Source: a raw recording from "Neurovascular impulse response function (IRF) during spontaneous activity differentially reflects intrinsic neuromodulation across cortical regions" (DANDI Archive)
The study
The authors use widefield imaging through cranial windows in awake, head-fixed mice to ask whether the coupling between spontaneous neuronal activity and haemodynamics depends on neuromodulation. Pupil, whisking and body movement track arousal.

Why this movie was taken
It is one of many recordings, some made before and some after noradrenergic receptor blockade; this one is from 30 to 40 min after injection. No stimulus is given, and the excerpt was not chosen for its content, so it may be uneventful. Female Thy1-jRGECO1a mouse with an implanted cannula; the metadata also list GRAB_NE, but no norepinephrine panel is shown. One hemisphere of dorsal cortex, anterior up, possibly rotated or mirrored. Left: population neuronal calcium (jRGECO1a), -6.6 to +11.7% dF/F. Right: total haemoglobin (blood volume), -3.4 to +4.4 uM. Both show change from each pixel's clip median; brighter is more. Single cells are not resolved. 181 frames, 0.3 s apart, 0 to 54 s; every second haemoglobin frame is interpolated. Maps are smoothed and fluorescence is haemoglobin-corrected, but vessel artefacts can remain; motion and bleaching are uncorrected. Spatial scale not recorded. Higher body-movement bins include 8-10, 18-20 and 48-50 s.

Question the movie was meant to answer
Under noradrenergic receptor blockade, how do spontaneous calcium and blood volume vary over the cortex, and how are they related in space and time?

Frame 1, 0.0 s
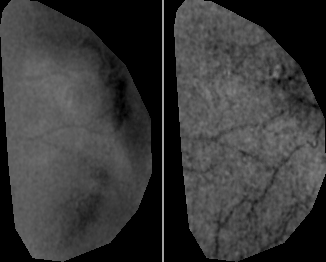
The dorsal cortex seen here is a sheet of neurons supplied by pial vessels that feed penetrating arterioles and capillaries. When local excitatory neurons fire, calcium enters them and jRGECO1a, expressed under Thy1, brightens as a population signal. In other work, active neurons, interneurons and astrocytes relax arteriolar smooth muscle, so total haemoglobin rises roughly one to two seconds later. Noradrenaline from the locus coeruleus, released with arousal, normally alters neuronal excitability and can constrict vessels directly. With its receptors blocked, the movie asks how far blood volume still follows spontaneous activity.

At this moment the cortex is fairly quiet but not uniform. Calcium in the broad central and medial territory sits near its clip median, while an anterolateral strip and a posterior patch, possibly visual cortex, lie clearly below theirs, suggesting locally reduced firing; the strip's vessel-like texture means some haemoglobin artefact may contribute. Blood volume is below its median over almost the whole hemisphere, by about 1 uM on average. It is lowest anterolaterally and along the branching arteries there and posteriorly, which are probably somewhat narrowed. Both calcium lows therefore lie over reduced blood volume, but the deficit reaches well beyond them, so the two maps agree only partly. One frame cannot reveal lag or coupling.

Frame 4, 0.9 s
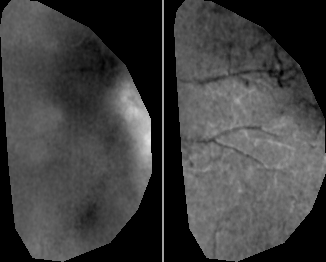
A spontaneous burst of neuronal calcium spreads along the lateral cortex, reversing the low seen there at the start. It begins as a weak rise at the mid-lateral margin by 0.3 s. A second, more anterior focus joins at 0.6 s, and by 0.9 s they have merged into one bright band. Two foci separated by quieter tissue suggest linked lateral, perhaps sensory, areas recruited together rather than a single smoothly advancing front. Neurons just medial and anterior to the band fall below their median, probably a quieter phase of the same network or local inhibition, while the posterior low persists.

Blood volume has not followed: the anterolateral deficit remains while central parenchyma rises slightly. A vascular response to a burst this new would not yet be expected, so this says nothing about uncoupling. The smooth vessels converging medially darken and fade within about 0.6 s, and some show paired edges. Small brain motion could produce that more easily than filling or emptying, so these vessels are weak evidence of volume.

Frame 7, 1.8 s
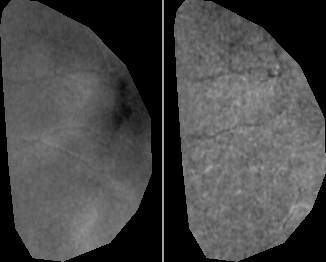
The lateral burst ends abruptly, after a brief moment when neurons across most of the hemisphere become more active. At 1.2 s calcium rises broadly, lifting the posterior low, while the brightest activity extends anteriorly along the lateral margin. By 1.5 s that anterolateral strip has dropped well below its median as posterior cortex stays raised, and by 1.8 s the low has narrowed and the rest is nearly even, with a mild rise in the formerly low posterior patch. This probably reflects widespread excitation followed by a local silent phase, perhaps from inhibition or lost recurrent drive. The indicator can follow such a fall, since neurons in Thy1-jRGECO1a mice lose half their signal in about 0.11-0.18 s [PMC6181368]. The strip's mottled texture still leaves room for some motion or haemoglobin artefact.

Blood volume moves more slowly: the anterior and anterolateral deficit fades towards the median, while central cortex settles slightly. The timing could fit the start of vessel dilation after the burst, but the recovery reaches beyond the active band, so a slow, independent vascular fluctuation is equally plausible.

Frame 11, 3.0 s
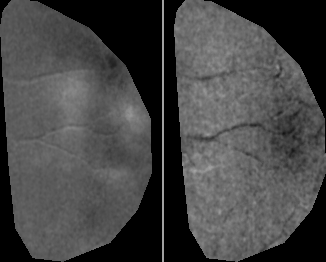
Lateral cortex keeps switching between quiet and active states, and its blood volume now begins to fall. The silent zone shifts anterolaterally by 2.1 s, reaches back along the lateral strip at 2.4 s while neurons at the extreme lateral margin become active, then retreats forward and has largely faded by 3.0 s. Central cortex is moderately active, with brief pauses, and a compact mid-lateral focus brightens where neurons were silent at 1.8 s. These reversals within 0.3–0.6 s probably reflect shifting excitation and inhibition among linked areas.

Anterolateral blood volume climbs back to its median by 2.1–2.4 s, about 1.2 s after the burst, which a small post-burst dilation could explain, though it rises no further. Total haemoglobin then dips in mid-lateral cortex from about 2.4–2.7 s and deepens by 3.0 s. The dip partly overlaps the calcium low of 1.5–2.4 s, so it could be a delayed response to reduced firing, or independent arteriolar constriction. Because the calcium low came first, simultaneous blood-volume contamination is a less likely cause of it, although motion artefact remains possible.

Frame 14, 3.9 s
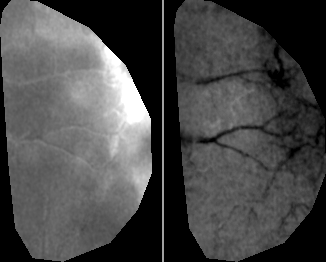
Lateral cortex keeps alternating, then fires strongly while blood volume is still low. At 3.3 s anterolateral neurons become active as central and posterior areas go quiet. By 3.6 s this reverses, and by 3.9 s the whole lateral margin from the anterior edge to mid-lateral cortex flares beyond the display range, with a weaker rise elsewhere. The near-antiphase switching suggests a network rhythm, though sampling every 0.3 s may alias a faster one. Bright vessel outlines at 3.9 s point to some motion or residual haemoglobin signal in the flare.

Total haemoglobin falls in anterior and lateral parenchyma and the anterolateral arterial branches, reaching more than 2 uM below the median by 3.6 s. This precedes the flare, so the flare cannot have started it. Because tissue and arteries fall together, vessel narrowing or emptying is plausible. The thick medial branches are less reliable: they darken too, but bright edges at 3.6 s suggest brain shift. Delayed response to earlier quiet, or independent vasomotion, both remain possible. Any dilation driven by this burst should come later.

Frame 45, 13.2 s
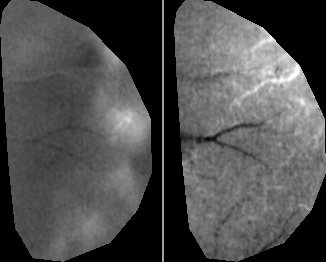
Bursts of firing are followed by arterial filling, and a widespread lull by a widespread loss of blood volume. After the lateral flare, neurons stay active over much of the hemisphere until about 5.4 s; lateral arteries and tissue then fill, reaching nearly 3 uM above the median at 6.0 s. Posterior and mid-lateral neurons flare at 8.1–8.7 s, at the start of the 8–10 s movement period, and the medial and posterior arterial trees fill strongly by 10.2 s, while anterolateral cortex, quiet from 8.4 s, stays slightly below its median. From 9.3 to 10.8 s neurons are quiet across most of the hemisphere apart from a brief rise at 9.9 s, and by 11.4 s blood volume is about 2 uM below its median almost everywhere. Reduced demand could explain this, as could shared arterial tone or systemic pressure.

Lateral neurons fire again at 11.1–11.7 s, and anterolateral arterial branches refill from about 12.3 s, before posterior cortex recovers. This delay fits neurovascular coupling despite the blockade. Posterior supply also climbs towards its median by 13.2 s with little firing there beforehand, so part of the refilling is probably a rebound or shared. At 13.2 s a mid-lateral calcium focus is active, while blood volume is highest more anteriorly.

The smooth vessels converging medially are probably veins. Their dark lines jump sideways between samples, so they report brain shift more than venous volume.

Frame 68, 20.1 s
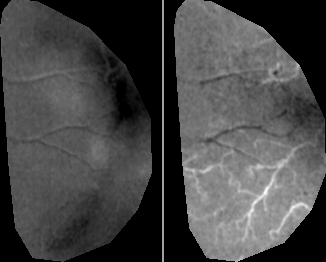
Anterior blood volume follows neuronal activity with a similar regional pattern, about one to two seconds late, but not every vascular change has a local antecedent. By 13.8 s the lateral and posterior arterial trees are all full, although posterior neurons had been mostly quiet for the previous two seconds, so a rebound or shared tone probably contributes. A strong mid-lateral burst at 14.7–15.0 s is followed by little filling, and blood volume is low throughout at 16.2 s. Anterolateral neurons then flare at 15.9 s and keep firing until 17.1 s, and the arteries there fill from 16.8 s and stand out by 17.7 s.

Anterior and posterior populations fire together at 18.0 s as movement begins, while mid-lateral cortex stays quiet. Anterior tissue blood volume peaks near 18.6 s, more than 4 uM above its median. A posterior arterial tree fills from 19.2 s and stands out at 20.1 s, while mid-lateral blood volume is reduced. Dilation driven locally by neurons probably explains this regional sequence better than a uniform pressure change, though movement may contribute. A delay of this size is close to the 1.5 s assumed for Thy1-jRGECO1a mice without blockade [PMC10592480].

By 20.1 s anterolateral and posterior neurons are quiet again, so vessels outlast the firing. Residual haemoglobin absorption may deepen the anterolateral low, but not where blood volume is also low.

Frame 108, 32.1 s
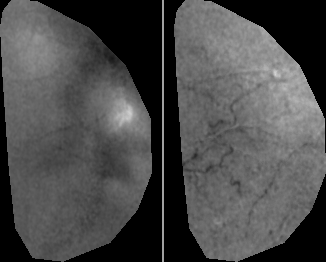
Blood volume again follows local bursts and silences by about 0.6–2 s, first posteriorly and then anterolaterally. Central neurons fire from 23.4 s and posterior neurons fire in a sustained burst until 25.2 s, and the medial and posterior arterial trees are full by 25.2 s, while anterolateral cortex, mostly quiet since 22.5 s, falls to about 2.5 uM below its median by 25.8 s. Opposite changes in neighbouring territories argue against a purely shared cause.

Anterolateral neurons are then active from 26.7 s, fire strongly at 28.2 s, fall silent by 29.1 s and fire again at 30.0–30.6 s. Total haemoglobin there peaks at 28.8 s, dips slightly below its median around 30.6 s and is about 1.5 uM above it by 32.1 s. This fits vessels responding to the first firing, the silence and then the new burst. Movement is lower than in the listed periods but stays above the recording's median, so a contribution from it cannot be excluded.

The lag puts the two signals in opposition at 29.1 and 30.6 s, when residual haemoglobin absorption could exaggerate the calcium swing, as its vessel-like mottling suggests. At 28.2 s both are high, which absorption alone would not produce. By 32.1 s the medial and posterior arteries filled at 25.2 s are dark, probably constricted, while a compact lateral population fires.

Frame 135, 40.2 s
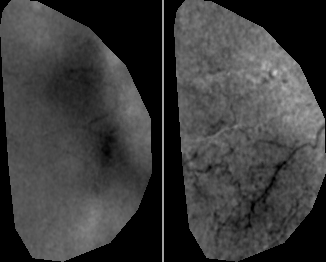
The cortex goes through a large blood-volume swing whose order partly repeats that of local firing. Anterolateral neurons flare at 33.9–34.5 s and their tissue fills by 36.0 s. Posterior neurons then fire in one of their strongest bursts, at 35.4–35.7 s, while mid-lateral cortex is quiet, and the posterior arterial tree changes from dark at 35.4 s to full at 37.2 s, about 1.5 s behind its neurons.

Anterolateral blood volume drains after its 36.0 s peak, following a silence there at 34.8–36.0 s. Central and mid-lateral populations fire at 36.9 s, but by 37.2 s neurons are quiet laterally and posteriorly with only a medial focus active. Total haemoglobin is then clearly low anterolaterally by 38.4 s and across the hemisphere by 39.3 s, when the posterior arteries have turned dark again, probably through constriction. Anterolateral neurons fire at 38.7–39.0 s, and blood volume there recovers by 40.2 s. Posterior neurons fire only briefly at 38.7 s before falling silent, and their supply stays low.

Local coupling could set this order, but the breadth of the fall suggests that shared arterial tone contributes. Low haemoglobin may exaggerate the lateral calcium flare at 39.6 s, but not the posterior low beneath equally depleted vessels. The smooth medial vessels show paired bright and dark edges at 37.8–38.4 s, which indicates brain shift.

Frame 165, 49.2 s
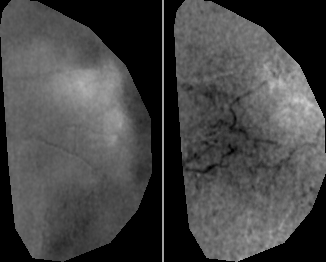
At 46.8 s blood volume closely reproduces the map of neuronal firing about 1–1.2 s earlier, the clearest sign yet that local coupling survives the blockade. At 45.6–45.9 s posterior and posterolateral neurons fire while anterolateral neurons are silent, as they mostly have been since 44.4 s. By 46.8 s the posterior arterial tree is full and anterolateral tissue and arteries are depleted by more than 2 uM. Because those two territories move in opposite directions, a shared pressure or tone change cannot explain the pattern, though it may add to it.

The pattern then turns over. At 47.7 s neurons fire along the lateral margin and posteriorly while central populations are quiet, and by 49.2 s total haemoglobin is raised anterolaterally, mildly recovering posteriorly, and low around dark, probably constricted central and medial arteries. This resemblance is looser, because the calcium map changed again within 0.3 s. Residual absorption could exaggerate the lateral calcium swings, but less so the posterior firing, which is strongest at 48.0 s.

Neurons flare across mid-lateral, central and posterior cortex at 48.6 s, during movement, sparing the anterior lateral margin, with vessel outlines that suggest some brain shift. The anterolateral refilling had already begun, so it probably answers the earlier burst.

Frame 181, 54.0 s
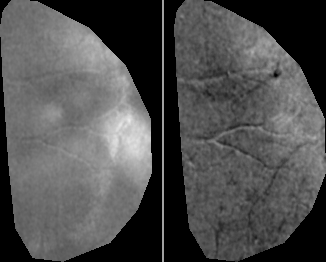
Local silences are again followed by local losses of blood volume, and renewed lateral firing by recovery. Central and medial arteries, dark at 49.2 s, recover by 50.1 s and medial and central tissue is raised by 50.7 s, as expected if the 48.6 s flare drove dilation, though movement could contribute. Anterolateral neurons are mostly quiet from 48.9 to 50.4 s and mid-lateral neurons from 49.5 s; anterolateral blood volume is already falling by 50.4 s and mid-lateral tissue is about 1.6 uM below its median at 51.6 s. Posterior neurons stay quiet from 49.8 s, and a posterior arterial tree darkens through 52.5–53.1 s, probably by constriction. Lateral neurons fire at 51.9–52.2 s and lateral blood volume recovers by 53.4 s, while a weak anterior deficit at 53.1 s follows anterior silence at 51.6 s.

The match is imperfect. The strong posterior burst of 48.0 s is followed by a rise of less than 1 uM there. A compact anterolateral vascular spot reaches its low at 52.2 s and only partly recovers, despite firing nearby at 50.7 s, although neurons at the spot were silent at 51.6 s. The mid-lateral calcium flare at 54.0 s is too recent to judge its vascular response, and paired vessel edges indicate brain shift.

Overall, blood volume still tracks spontaneous activity under blockade, about 1–2 s late. Without a pre-blockade comparison, this clip cannot show whether coupling became stronger or weaker.

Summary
Firing excitatory neurons raise jRGECO1a calcium. Their activity, relayed through vasoactive signals, is thought to relax arterioles so that total haemoglobin rises later. Throughout the clip, lateral cortex switches irregularly between bursts and silences lasting from about 0.3 s to 2.4 s, nearly simultaneous along the anterolateral strip, with longer active spells near 4–6, 26.7–28.2 and 30–32 s. Blood volume changes more slowly, as swings about 4–5 s apart (near 0.2 Hz), a rhythm that calcium shows only weakly. Early on (0–4 s) the maps matched poorly. Lateral arteries filled at 6.0 s after sustained firing, and medial and posterior trees at 10.2 s after a flare at 8.1 s. A hemisphere-wide lull preceded a hemisphere-wide loss at 11.4 s. Anterior then posterior trees filled at 17.7–20.1 s, the posterior tree again at 25.2 and 37.2 s after strong posterior bursts, and local losses followed silences at 51–53 s. About half of the regional blood-volume variance is shared across the hemisphere, so shared tone, pressure or widespread firing adds to local control. Brain shift makes the smooth medial vessels poor evidence of volume change.

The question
Partly answered. Calcium varies as fast, patchy bursts, strongest laterally, with occasional widespread flares. Blood volume varies as slower regional swings led by particular arterial trees. The same territories rise and fall in both maps, with blood volume best matching calcium 1.5–1.8 s earlier over most of the hemisphere. The match is well above that of time-shifted signals and remains, with a 1.5 s delay, when the hemisphere-wide change is removed; it then fades with distance, so it is local. The clearest single example is calcium at 45.6 s against haemoglobin at 46.8 s. A common delayed response explains only about a quarter of the blood-volume variance. Coupling is uneven: posterior trees refilled at 12.6–13.8 s with little local firing, and the posterior burst of 48.0 s had a small response compared with that of 35.7 s. The rhythmic swings also make single matches by eye unreliable. A 1.5 s delay has been assumed in Thy1-jRGECO1a mice without blockade [PMC10592480]. One pre-injection excerpt from this mouse has smaller swings in both maps, a weaker match and a local delay near 0.9 s; one from 80–90 min after injection has slower vascular swings and a delay near 2.7 s. Single excerpts in different behavioural states cannot show what blockade changed.

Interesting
1. Lateral neurons burst and fall silent almost together along the anterolateral strip, and this synchrony fades steadily to nothing towards posterior cortex. This could mark linked sensory or motor areas. A drowsy state is possible but poorly supported, since movement stays above its recording median. The pattern is clear, but its cause is a guess and haemoglobin absorption may exaggerate it. Field-potential recording and functional mapping, with matched pre-injection recordings, would test it.

2. Neighbouring arterial trees change independently. Anterolateral branches are full while posterior ones are depleted at 12.6 s, the reverse holds at 25.8 and 46.8 s, and the posterior tree stays dark as anterolateral tissue recovers at 40.2 s. Each tree may integrate demand over its own territory. I am moderately confident; two-photon diameter measurements during local optogenetic activation would test it.

3. Widespread calcium flares fall in each of the strongest movement periods (8.1, 18.0 and 48.6 s), although flares as large at 5.1 and 23.4–24.9 s do not. Non-noradrenergic arousal signals, perhaps cholinergic, could contribute. Confidence is low, because movement never falls to its recording median in this clip and brain shift may add brightness. Motion-corrected imaging with an acetylcholine sensor and cholinergic blockade would test it.

